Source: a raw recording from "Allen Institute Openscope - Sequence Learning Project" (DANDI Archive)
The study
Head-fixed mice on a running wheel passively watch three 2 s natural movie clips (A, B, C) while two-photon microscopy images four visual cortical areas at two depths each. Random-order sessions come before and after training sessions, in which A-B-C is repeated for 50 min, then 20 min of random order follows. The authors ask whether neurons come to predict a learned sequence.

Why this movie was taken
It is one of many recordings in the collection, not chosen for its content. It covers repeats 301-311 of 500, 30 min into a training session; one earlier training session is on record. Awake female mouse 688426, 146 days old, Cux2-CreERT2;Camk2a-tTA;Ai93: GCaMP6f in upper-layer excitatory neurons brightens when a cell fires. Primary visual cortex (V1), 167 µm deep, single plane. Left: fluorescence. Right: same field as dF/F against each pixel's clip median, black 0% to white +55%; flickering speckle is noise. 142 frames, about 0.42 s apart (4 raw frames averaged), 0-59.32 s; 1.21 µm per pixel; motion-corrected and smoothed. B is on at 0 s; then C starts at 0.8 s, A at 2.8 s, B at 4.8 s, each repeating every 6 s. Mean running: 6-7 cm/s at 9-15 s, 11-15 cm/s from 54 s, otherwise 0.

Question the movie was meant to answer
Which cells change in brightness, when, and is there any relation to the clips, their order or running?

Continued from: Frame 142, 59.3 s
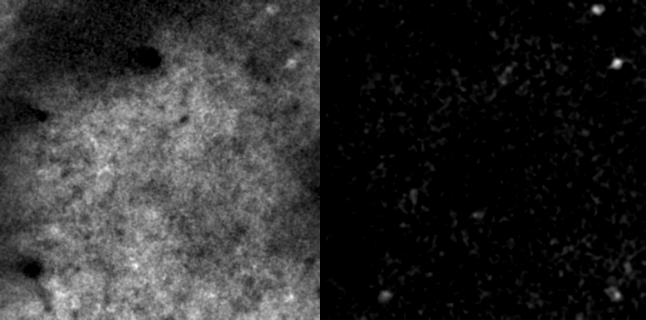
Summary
Excitatory neurons in upper V1 combine relayed visual input with local and top-down signals. They fire here in sparse bursts, which GCaMP6f shows as calcium rises that usually fade within one to three frames. The active set turns over continually within clips, and between bursts the plane often falls almost silent, as at 1.7, 18.1 and 31.1-32.4 s, although the clips keep playing. Under this turnover the same cells return at the same moments. The active pattern resembles itself again after 6, 12, 18 and 24 s (correlation 0.15-0.31, against about zero or below at most other lags), and 28 of 72 sites active in at least two frames are clip-locked beyond chance (p < 0.01, each tested separately). Early A recruits the most cells. Each response fails or changes in strength from pass to pass, as expected of brief, well-timed movie responses with variable gain, which other work found across weeks (PMC8397750). Firing broadens around 56.4-57.6 s during fast running, then contracts by 59.3 s.

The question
Largely answered for the clips. In B, a lower-left soma fires about 1.0-1.3 s in (7 of 10 passes), an upper-right one at about 0.5-1.2 s (7 of 11), and a soma beside the dark vessel area just before C (8 of 10). A right-side structure fires at C's onset (4 of 10) and a left-side soma late in C (7 of 10). In A, a ring-shaped soma fires early (8 of 10), then one beside a small vessel (6 of 10), a lower-edge one (7 of 10) and a central one (4 of 10). Some are not exclusive: the ring-shaped cell also fires in B and C, and one left-centre cell fires in both B and C (53.0, 55.5 s). Running shows no consistent effect: about three active cells per frame with or without it. This clip alone cannot test order, but a random-order recording of the same field a day earlier can, in part. There the small-vessel and lower-edge A cells each answered 5 of 8 A clips and none of 21 other presentations, and the late-B cell answered 4 of 11 B clips and nothing else. The right-side structure fired as B ended in 5 of 11 cases, whether B, A or C followed, and after nothing else. So for these cells image content suffices, and the C-onset burst is better read as B's last images than as anticipation of C. Whether learning adds to their gain is untested. No reliable population-wide ramp precedes switches.

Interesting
First, the two B cells respond together in some passes and singly in others (11.8, 35.8, 42.1 s). They may share visual input while internal state or eye position decides whether each reaches threshold. I am confident of the recurrence, less so of the cause. Test it across all 500 repeats with pupil and gaze tracking, comparing noise correlations with shuffled trials.

Second, three neighbouring left-side cells fire in turn from 56.4 to 57.6 s. The first to fade is the late-C cell at its usual delay, so successive image preferences are at least as likely as local excitation. Confidence is low from one pass. Test for the same order in other repeats, with faster imaging, then stimulate one cell by holographic optogenetics.

Third, the background sinks 3-4% across the plane at 12.6 and 59.3 s during running, but also at 30.3 s at rest. Tissue detail stays equally sharp, which argues against a focus shift. Reduced neuropil activity or light absorption by blood remain; the latter changes even activity-independent GFP signals, by about 1% at running onset (PMC12119086). I am confident of the dips, not of their source. Test with a calcium-insensitive red label and vessel-diameter measurements.

